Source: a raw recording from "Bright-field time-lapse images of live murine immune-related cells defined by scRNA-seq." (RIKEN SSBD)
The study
The depositors filmed single live mouse cells in bright field, then isolated each with an automated cell picker and assigned its type by single-cell RNA sequencing. One set covers three cell lines (T cell, leukemia, hematopoietic progenitor), apparently imaged as a mixture (inferred from the file name); the other covers primary blood CD4+ T, CD8+ T and B cells.

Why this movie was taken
It is one of many recordings in a collection pairing a cell's live appearance with its sequencing-defined type, and was not chosen for a particular event. This cell was typed as the leukemia line. No treatment, stimulus or control is recorded; medium, temperature and substrate are unknown. Greyscale transmitted light, Nikon Ti2-E, 20x objective, one focal plane, no fluorescent marker: brightness is optical contrast and depends on focus. 30 frames, 1 min apart, 0 to 29 min. The field is a 32 x 32 µm crop, enlarged 4x from 100 x 100 px (0.08 µm per pixel as shown), with fixed contrast and no frames dropped or averaged. The crop appears re-centred on the cell in each frame (inferred), so travel across the dish cannot be read and neighbours or debris may shift with it. Any other cell in view is of unknown type.

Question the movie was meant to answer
What do the shape, outline and internal texture of this live cell look like over 29 min, and do they change?

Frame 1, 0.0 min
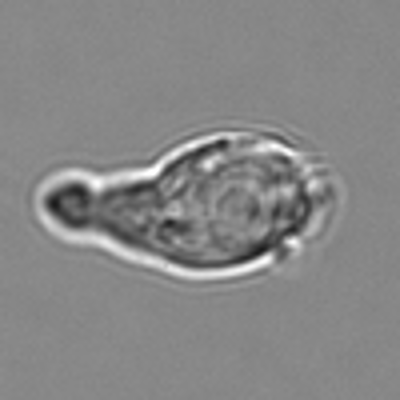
This mouse leukemia cell is polarised along one axis, with the hand-mirror shape typical of a crawling white blood cell. In migrating leukocytes generally, actin polymerisation pushes out protrusions at the front, while myosin II contracts the cortex at the rear and gathers it into a uropod, with the nucleus carried in between. Small GTPases such as Rac (front) and Rho (rear) keep the two ends distinct, and a cell can polarise this way without any external gradient.

Here the cell is about 24 µm long and 11 µm across its body. The body narrows through a neck to a compact knob, probably the uropod. At the opposite end the smooth outline breaks into thin, uneven folds, probably ruffles or a small lamella and so the likely front. The rounded region with ring-like texture in the wide part is probably the nucleus; the rings may be partly diffraction. Dark and bright granules, probably vesicles or other organelles, cluster between it and the neck, where leukocytes often keep their centrosome and Golgi.

The continuous outline and structured interior suggest a living, intact cell. With no stimulus recorded, the movie tests whether this polarity persists, reverses or collapses. Because the crop probably follows the cell, shape must stand in for travel, and a stalled cell could look the same.

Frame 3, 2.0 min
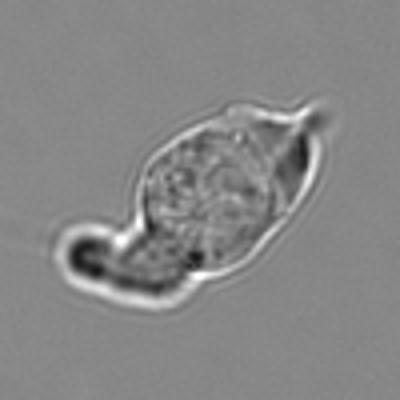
The cell is turning by building a new leading edge to one side of its old front while keeping the same rear. By 1 min it has pushed a broad, rounded lobe from one flank of the front. By 2 min the body has lined up with that lobe, roughly 45° off the original axis, while the knob and its stalk trail at an angle. That bend argues against the cell simply rotating as a rigid object, and supports the earlier front and uropod assignments.

Local Rac-driven actin assembly probably made the lobe, although pressure-driven blebbing could do so as quickly. The lobe has since given way to a pointed front with smooth, granule-free areas between straight ridges, probably thin folded membrane whose actin network excludes organelles. The fainter body outline suggests flattening, partly subject to focus, while the rear stays thick and rounded. The constriction between them probably reflects myosin II contraction. Overall length is still about 24 µm, so polarity has been redirected rather than lost.

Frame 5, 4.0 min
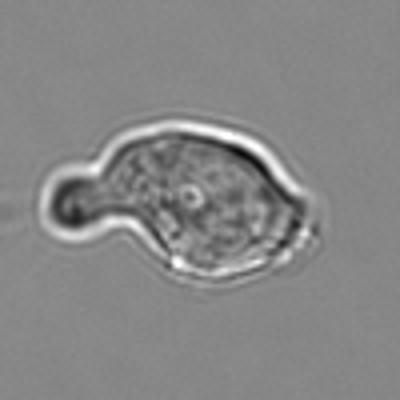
The cell has shortened and then re-extended along a new axis, with two protrusions apparently competing before one took over. At 3 min it is broad and only about 18 µm long, its rear stalk largely drawn into the body. One rounded lobe bulges beside the knob, its outer rim reversed in contrast relative to the rest of the outline, as if it sat at a different height; a thicker, blunt lobe swells from the far side. By 4 min the first is gone, and a beaded, ruffled edge has formed on the far side, with the cell back to about 22 µm. In leukocytes generally, rival fronts compete for limited Rac-activating components and membrane tension, which could explain the winner, though rear contraction pushing cytoplasm forward is another route. The raised lobe may also be the old body being swung aside, not a true front.

The knob persists through both turns and regains a narrow neck, strengthening the uropod assignment. Faint lines now trail behind it that could not be made out with confidence before the turn; they may be membrane tethers drawn out as the rear moved, suggesting adhesion there, or may only have come into focus. The ring of nearly 2 µm now sharp in mid-body could be a vacuole or a nucleolus; it may simply have come into focus.

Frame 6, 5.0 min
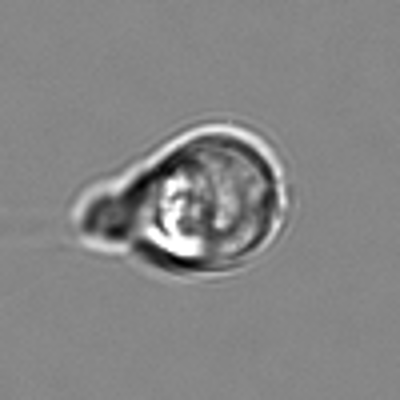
The cell has pulled in its front and rounded up without giving up its rear. The ruffled edge seen at 4 min is gone, replaced by a smooth, evenly curved margin, and overall length falls from about 22 to 17 µm. The knob sits closer to the body, its neck now a short, broad taper. Loss of actin-driven protrusion or front adhesion, with myosin II tension pulling the cortex in, would probably do this within a minute.

Because the cell covers less area, it has probably become taller. A thicker body bends light more strongly, which, with focus, probably explains the intense contrast near the neck; it need not mean new organelles. The mid-body ring can no longer be identified, so its nature stays open.

Faint lines still trail from the knob, consistent with tethers. This second shortening after 3 min suggests repeated extension and retraction, though one minute cannot exclude lasting detachment. The retained knob and lack of blebs give no sign of mitotic rounding or death.

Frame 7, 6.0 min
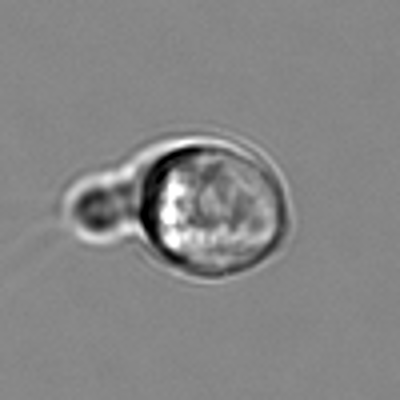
The cell has stayed withdrawn at its front while its rear has become more distinct. The broad taper of 5 min has become a narrow neck, joining a nearly round body of about 10 by 12 µm to the uropod-like knob. Cytoplasm from the taper has probably been squeezed into the body or knob by myosin II tension in the cortex, perhaps strongest at the neck. A rear held by adhesion while the body recoils could give the same shape. The small knob predates this constriction, so nothing here suggests division.

The margin opposite the knob remains smooth, so no new front has formed, whereas the cell re-extended within a minute of its 3 min shortening. The clearest trailing line now leaves the knob obliquely, about 30° from the earlier axial one, which has dimmed almost to nothing. Either a second tether has been drawn out or come into focus, or the knob has shifted relative to the anchor of the first. The bright zone has narrowed to a band at the body's rear, probably refraction through the rounder cell.

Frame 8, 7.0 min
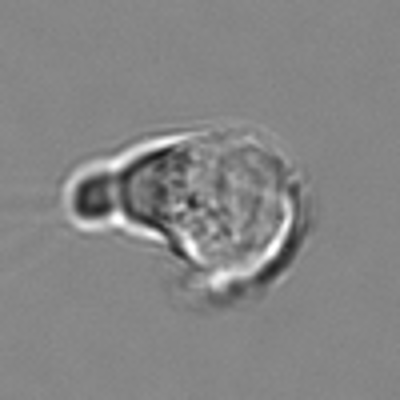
The cell has ended its pause and is spreading again, with the old rear still in place. The smooth, round margin opposite the knob has become a broad, uneven front. A thick curved rim and faint folds run from the far end round onto one flank, and the cell is now nearly 20 µm long and about 15 µm across its widest part. Renewed actin assembly, probably Rac-driven, would explain this breadth. The rim's reversed contrast, like that of the lobe at 3 min, suggests that it sits at a different height from the rest of the edge, as a lifted ruffle would.

The body has probably flattened as it spread: the intense rear band has vanished and fine granules are resolved, supporting refraction as the band's cause. These granules lie between the neck and a smoother region nearer the front, probably the nucleus, as at the start.

The body again tapers into the knob, so cytoplasm has probably refilled the rear as tension there eased. Two faint lines now diverge from the knob, one axial and one oblique, so the rear probably trails more than one tether. This quick recovery favours repeated extension and retraction over lasting detachment.

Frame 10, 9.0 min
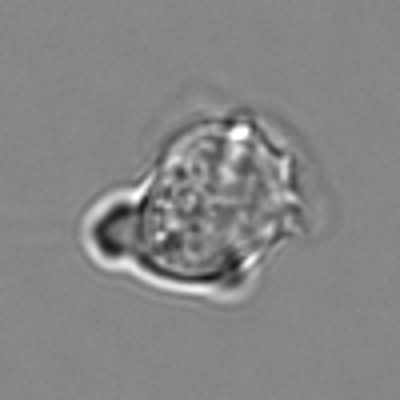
The cell has replaced one front with another while its rear stays in place. By 8 min a blunt, smooth lobe, about 9 µm wide and free of large granules, had swelled from the side where the raised rim sat at 7 min. An indentation and a dark arc divided it from the granular body. It was either a pressure-driven bleb, with the arc marking old cortex at its base, or a thick actin-filled pseudopod; the arc could also be refraction where the thicker body begins.

By 9 min the lobe is gone as a separate structure, and a broad, jagged front has formed, centred more toward the opposite flank. Its angular folds suggest actin-driven ruffling. The faint contour beyond them may be a very thin lamella or only a diffraction fringe.

Granules and small ring-shaped structures still gather near the knob, so internal polarity has outlasted the switch. Faint lines still trail from the knob, consistent with tethers, as the front searches around a stable rear.

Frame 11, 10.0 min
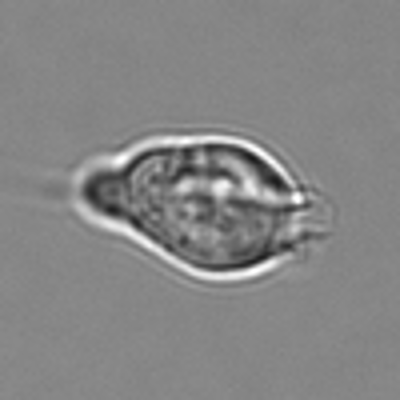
The cell has focused its broad front into a narrow one in line with its rear. Between 9 and 10 min the body narrowed from about 15 to 12 µm while the cell lengthened from about 18 to nearly 21 µm, and the jagged edge shrank to a small tuft opposite the knob. Two thin spikes or folds frame a faint, granule-free area there, probably a remnant lamella. Cortical myosin II probably drew in the flanks, now smooth and strongly refracting, as if thicker, while actin assembly persisted at the tip; loss of side adhesion could give the same shape.

A ridge runs from the tip back over the body, probably membrane folded as the front narrowed, though it could partly outline the nucleus. Fine granules remain near the knob, whose neck has broadened to a taper. The trailing lines now follow the cell's axis, as tethers would behind a straight-moving cell, although fluid drag could also align them.

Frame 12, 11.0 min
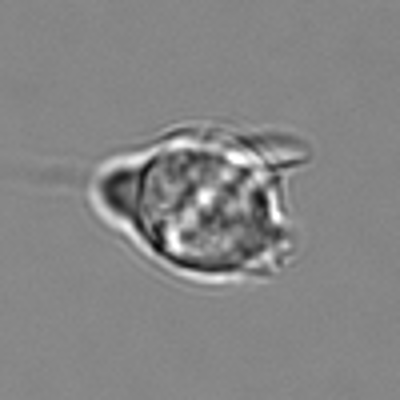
The cell has lost its single narrow front within a minute and now carries two separate protrusions. A smooth, granule-free blade, about 6 µm long and just under 3 µm wide, extends from one front flank, while a small crumpled ruffle remains on the other. The margin between them is nearly straight, so the centre of the front has probably stalled or been pulled in while actin assembly continued at the corners. As at 3 min, these may be rival fronts, though the blade could also be a fold of the earlier edge peeling away. Layered contours running from the blade back along the flank suggest a thin sheet.

The cell has shortened from nearly 21 to about 18 µm and its body has rounded, so myosin II tension is probably dominating. Coarser internal contrast fits a thicker body, though focus may contribute, and the nucleus cannot be identified with confidence. The sharp curved line that bounded the granular body at 8 and 9 min, and faded as the neck opened at 10 min, is back, again setting off a clear, wedge-shaped rear. Organelles are probably excluded from the uropod whenever the neck tightens, although the rounder body overlapping the knob could draw the same line. The faint lines still trail from it, so the rear remains in place.

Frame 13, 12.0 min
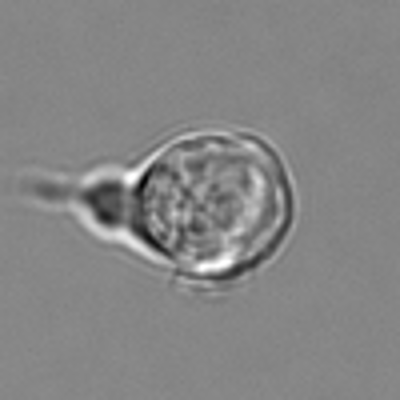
The cell has given up both corner protrusions for a single broad, smooth front. The blade and the ruffle are gone, and a rounded rim now spans the gap, so neither rival visibly won. Instead of simply recoiling, the middle of the front has moved from about 15 to 17 µm from the knob's tip, probably through cytoplasm pushed forward by rear contraction or renewed actin assembly. A clear crescent, largely free of granules, lies behind the rim. The rim's contrast is reversed relative to the rear cortex and breaks sharply at the flank, as with the raised rim at 7 min, so it probably sits at a different height.

The rear has sharpened from a wedge to a distinct knob, consistent with stronger contraction at the neck. The faint trailing lines now look like a stalk roughly 2 µm wide joined to the knob. That favours a real cell extension, perhaps a thick tether under pull, though a shift in focus may have revealed it. Fine granules still crowd the rear, keeping internal polarity.

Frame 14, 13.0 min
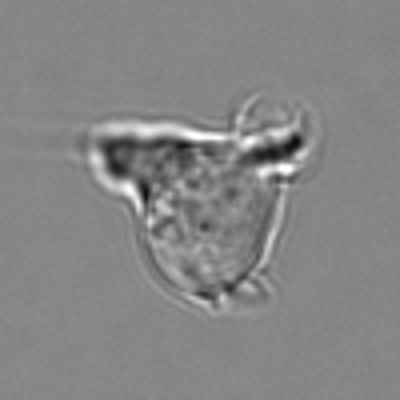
The cell has broken its single round front into two protrusions and swung its body to one side of the knob. The body now bulges about 14 µm across, away from a nearly straight flank that runs from the knob to one front corner. That corner carries a dense ridge about 5 µm long with a thin, rounded veil beside it, probably a lifted, folded ruffle, while a smaller veil projects from the far corner. The margin between them is smooth and almost straight, as at 11 min, so active corners around a stalled middle may be a recurring state. Local actin assembly probably drives the veils, and tension in the cortex could straighten the flank.

The fainter body edge and well-resolved granules suggest flattening. The neck has filled into a broad taper, probably as rear tension eased. The stalk seen at 12 min is again only faint parallel lines, so it may have thinned or left focus. The knob persists, though granules are less tightly gathered near it.

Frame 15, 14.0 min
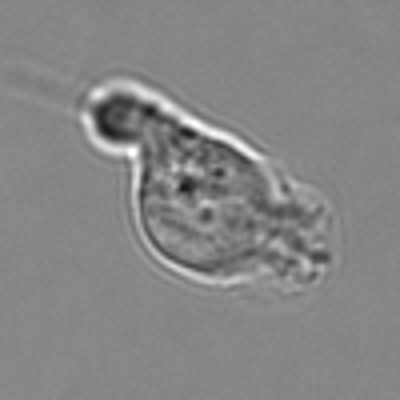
The cell has resolved its two protrusions into one broad, ruffled front and re-extended, from about 18 to nearly 24 µm, matching its longest earlier shape. The new front fills the sector between the corners active at 13 min, so the stalled middle has restarted or the two veils have merged; one minute is too coarse to tell. Its crumpled folds lie within a faint, rounded outline, probably a thin lamella whose actin-rich ruffles lift and fold back.

The body has narrowed from about 14 to 11 µm and the knob is again rounded, with a sharp notch on one side of the neck. Rear and cortical myosin II contraction probably helped push cytoplasm forward as actin extended the front. The trailing lines have swung toward the new axis, as tethers or drag would allow.

Granules again lie mainly between the knob and a smoother region, probably the nucleus. A dark spot with a pale rim there, near a similar spot at 13 min, may be a nucleolus.

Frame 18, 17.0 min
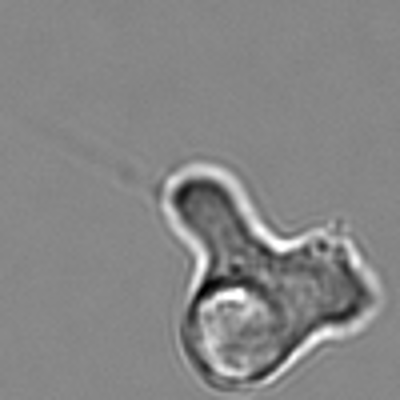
The cell has spread its broadest thin lamella so far and then lost it, leaving a branched shape. At 15 min the front was drawn into a dense, folded tuft. By 16 min a very thin, fan-shaped lamella reached some 6 µm beyond a flattened body, its curved ridges suggesting actin-driven ruffling. By 17 min the sheet had gone, leaving two thick arms: a rounded lobe about 8 µm across in the sector the lamella had filled, and a blunt arm carrying only a small beaded ruffle. The thick part of the cell covers no less area than before, so it was the sheet that collapsed and not the whole cell.

Myosin II tension, or lost front adhesion, probably recoiled the sheet and pushed cytoplasm into both arms. The lobe's bright, textured interior bounded by a dark arc could be a raised bleb acting as a lens, the nucleus squeezed into it, or less likely a giant vacuole.

The knob has swollen into a smooth cylinder about 5 µm wide, so cytoplasm has probably also filled the rear. The trailing lines persist, with a small bead near the cell, supporting a membrane tether. The cell sits about 8 µm off the centre of the view at 17 min, so the view had not kept up with it; this cannot be read as a lurch.

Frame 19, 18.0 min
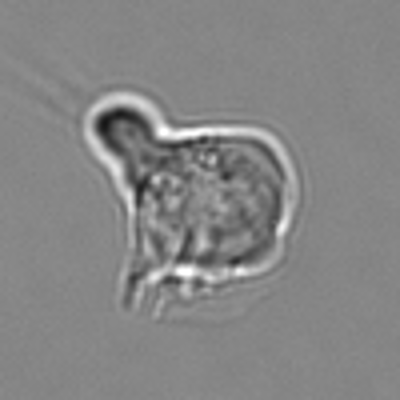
The cell has absorbed both thick arms into one body and is building a thin front again. The rounded lobe and the blunt arm of 17 min have merged into a smooth, nearly square body about 12 µm across. In the sector the lobe held, a faint curved outline now lies up to about 3 µm beyond the thick edge, probably a new lamella. Straight ridges at one corner, some running back over the body, are probably actin-supported folds or spikes. Actin assembly has probably taken over from pressure-driven swelling there, while cortical tension rounded off the other arm.

The lobe's bright, dark-rimmed interior vanished within a minute, which makes a giant vacuole still less likely; a raised bleb or a displaced nucleus both remain possible.

The rear has shortened from a cylinder to a rounded knob, and small ring-shaped structures, probably vesicles, again lie near its neck. The trailing lines persist, so the cell has recovered from its branched state with the same rear.

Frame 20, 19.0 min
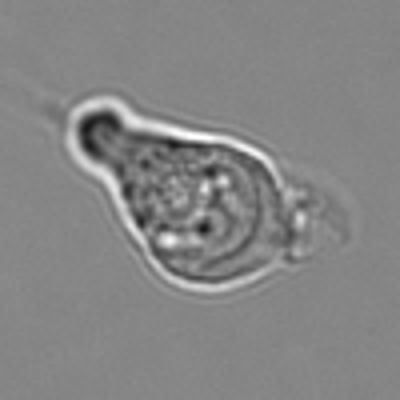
The cell has moved its front about a quarter turn around the body and restored a straight front-to-rear axis. The side lamella and corner ridges of 18 min are gone. A thin, fan-shaped sheet now reaches about 5 µm beyond the formerly smooth margin roughly opposite the knob. Actin assembly, probably Rac-driven, has likely switched sectors, while myosin II tension smoothed the flanks. The bright beads at the sheet's base are probably small ruffles where the thick body meets the lamella.

The body has become a smooth teardrop and total length has risen from about 20 to 24 µm, again near its maximum. The knob remains rounded on a broad taper, and a short stub on the trailing line is consistent with a tether.

A curved contour now parallels the front margin, about 2 µm behind it, with fine granules packed toward the neck. It may be the nucleus's front edge, with dark spots as possible nucleoli, but a cortical fold or a focus change could also reveal such an arc.

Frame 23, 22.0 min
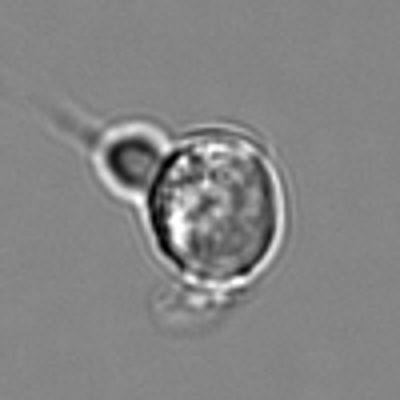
The cell has withdrawn its old front, rounded its body and started a new front about a quarter turn away, all with the same rear. At 20 min the fan-shaped sheet had shifted to one flank beside a dense, folded tuft, and by 21 min only a beaded edge, a small tuft and a faint veil remained. Most recoil came in the last minute, when length fell from about 21 to 17 µm. Myosin II tension probably drove it, perhaps once front adhesion failed.

The body is again about 10 by 12 µm, as at 6 min, with intense contrast fitting a taller cell. This time, however, a thin lamella reaches about 4 µm from one side, so actin-driven protrusion can continue locally while the body contracts.

The neck narrowed, reopened, then narrowed sharply, leaving a granule-free knob. A stalk shows beside it, as at 12 min, perhaps a tether stretched by the recoil or lifted into focus. The curved contour of 19 min is lost, so its nuclear identity stays unsupported.

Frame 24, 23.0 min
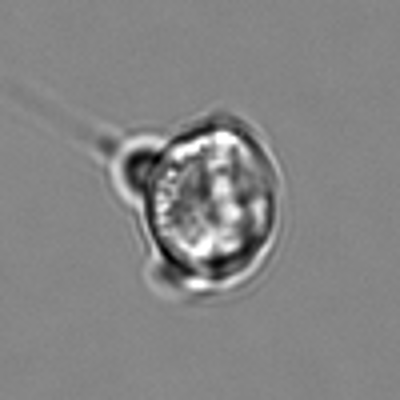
The cell has contracted to its shortest length so far, about 15 µm from knob to far margin, and pulled in the lamella it was building at 22 min. The thick part of the cell covers about a fifth less area than usual, much as it did at 5 and 6 min, so the extra shortening comes from the rear being drawn in rather than from a smaller body. Only a blunt, shaded stub about 2 µm long remains on that flank, so actin assembly there probably lost to myosin II tension, or the sheet failed to adhere. The early front did not rescue this contraction.

The knob has also shrunk and now sits against the body, with its neck almost gone. The uropod's cytoplasm has probably been drawn into the body, although the taller body could partly overlap it. The trailing lines still meet it at a dark bead, so the rear remains marked.

A row of bright beads lines the rear cortex, perhaps vesicles or membrane wrinkled by contraction. A low corner on the flank opposite the stub may be a new protrusion starting. The coarse interior fits a thicker, lens-like cell, so the nucleus cannot be identified.

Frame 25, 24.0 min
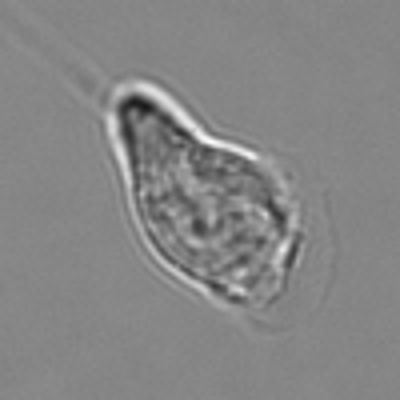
The cell has recovered from its tightest contraction within a minute and is polarised again, with the same rear. Its thick body has lengthened from about 15 to 21 µm, and a very thin, rounded lamella reaches about 3 µm beyond a folded edge, bringing the total close to its maximum. This front lies opposite the knob, on a margin that was smooth at 23 min. Neither the flank stub nor the opposite corner became the new front, so my suggestion that the corner was a starting protrusion is not supported. Actin assembly has probably restarted in a fresh sector as myosin II tension relaxed.

The knob and neck have opened into a broad, blunt taper, probably refilled with cytoplasm. The fall in internal contrast fits a flatter cell. The rear row of bright beads is gone, which favours wrinkled membrane or refraction over stable vesicles. Fine granules now extend through much of the body, and a dark mid-body spot may be a nucleolus, but no nuclear outline is clear. The trailing lines persist along the axis, as tethers would.

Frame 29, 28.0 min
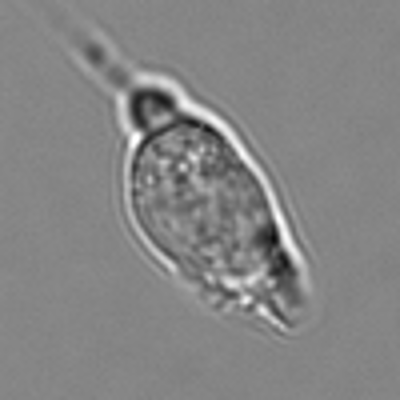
The cell has rebuilt its front repeatedly within roughly the same sector opposite the knob, rather than turning to a new side. The lamella swept toward one flank by 25 min, leaving a small veil while dense ridges lay over the body, probably folded ruffles. By 26 min it had withdrawn to a smooth, beaded rim. Two dark-tipped projections with thin membrane between them followed at 27 min, and by 28 min a thick, smooth arm with a pointed fold flanks a crumpled ruffle, at about 23 µm total length. Renewed actin assembly probably drives each protrusion.

The rear cycled too: a sharp neck formed by 26 min, reopened, then returned. Myosin II probably tightens it, though the curved line across it may be partly body overlapping the granule-free knob. Granules again crowd behind that line.

The trailing stalk has thickened and beaded since 27 min, as pearling tethers do elsewhere. Its main bead stayed 4–5 µm from the knob, suggesting it moved with the cell or the rear barely advanced.

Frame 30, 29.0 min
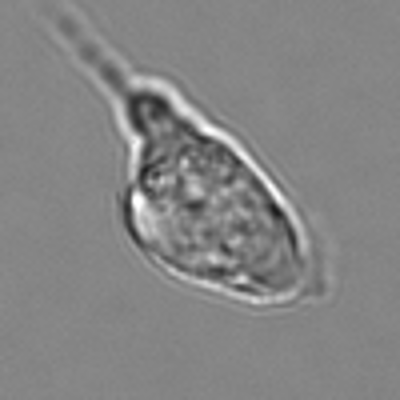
The cell ends the movie by withdrawing its ruffled front while its rear stays in place. The thick arm and crumpled ruffle are replaced by a smooth, blunt margin, and the thick body now spans about 21 µm. A very faint sheet reaches some 2 µm past the flank where the arm lay, probably a thin lamella, so actin assembly may continue there as cortical tension smooths the rest.

On the opposite flank a rim about 4 µm long has reversed contrast and ends at a notch, like those at 7 and 12 min. It is probably a lifted fold or a shallow bleb.

The curved line across the neck has gone and granular cytoplasm continues into a taper, as if rear tension eased. The stalk now shows three beads 2–3 µm apart, strengthening the pearling-tether reading, though focus may contribute.

Over 29 min the front was repeatedly built, moved and lost around one persistent rear; net migration remains unknown.

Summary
This leukemia cell behaves like a polarised crawling leukocyte, rebuilding its front around a lasting rear. In leukocytes generally, Rac-driven actin assembly extends the front and myosin II contracts the rear; neither was imaged here. The cell starts about 24 µm long with a knob-like rear, probably a uropod. It turns by growing a side lobe (1–2 min), shortens at 3 min and re-extends by 4 min. It then rounds up (5–6 min) and spreads again (7 min). Paired protrusions flank a nearly straight margin at 11 and 13 min, before one broad front forms at 14 min. A thin fan at 16 min collapses into two thick arms by 17 min; a straight axis returns by 19 min. The cell is shortest at 23 min, about 15 µm, with its footprint about a fifth below usual as at 5–6 min, yet re-extends within a minute. It ends with a blunt front and a beaded trailing stalk. The knob shrinks and refills but always marks the same end.

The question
The cell is an elongated teardrop or hand mirror for much of the movie, with a smooth thick-body outline, a rear knob and a changeable, often ruffled front. Shape and outline clearly change: compare 0, 7, 13, 19 and 29 min, plus the contraction and recovery at 23–24 min. For these the answer is clear. Texture is answered only partly. Granules usually gather toward the rear, but spread more widely at 13 and 24 min. Internal contrast roughly doubles when the cell is most compact (5–6 and 23 min), so thickness and focus may explain much of it. No nuclear outline can be followed throughout. These features are not uniform in the line: of three other leukemia cells in the collection, one also kept a knobbed rear with trailing lines, one rounded up for about 12 min before polarising again, and one stayed mostly round with brief protrusions. Travel is unreadable: the view usually follows the cell, but left it about 8 µm off centre at 17 min.

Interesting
1. The front is rebuilt repeatedly while the rear persists, most strikingly at 23–24 min. Rear contraction or adhesion may preserve polarity while actin assembly restarts in new sectors; in neutrophil-like HL60 cells, strong rear myosin II makes the rear refractory to new front signals (PMC8595366). I am sure of the shapes, not the mechanism. Actin and myosin II reporters filmed every few seconds, with Arp2/3 or myosin II inhibition, would test it.

2. Trailing lines are not clear before the first turn, are plain from 3 min and split in two at 6–7 min. One thickens briefly into a stalk at 12, 15 and 22 min, then stays thick from 27 min, with three beads at 29 min. These could be membrane tethers or retraction fibres, the last one pearling; beaded membrane nanotubes are known, but tension and membrane composition can both produce them (PMC7018976). I am moderately confident they belong to the cell. Membrane dye, focal stacks and interference reflection would show continuity and anchoring, and uncropped images would show whether the beads travel with the cell.

3. Rims of reversed contrast appear at 3, 7, 12 and 29 min, and thick lobes at 8 and 17 min. The cell may mix lifted actin ruffles with pressure-driven blebs. Blebs elsewhere expand in 10–30 s and retract over 1–2 min (PMC4632591), too fast to follow at one frame a minute. Confidence is low, since focus could mimic both. Fast volumetric imaging of membrane and actin would help: new blebs initially lack cortical actin, whereas ruffles contain it.

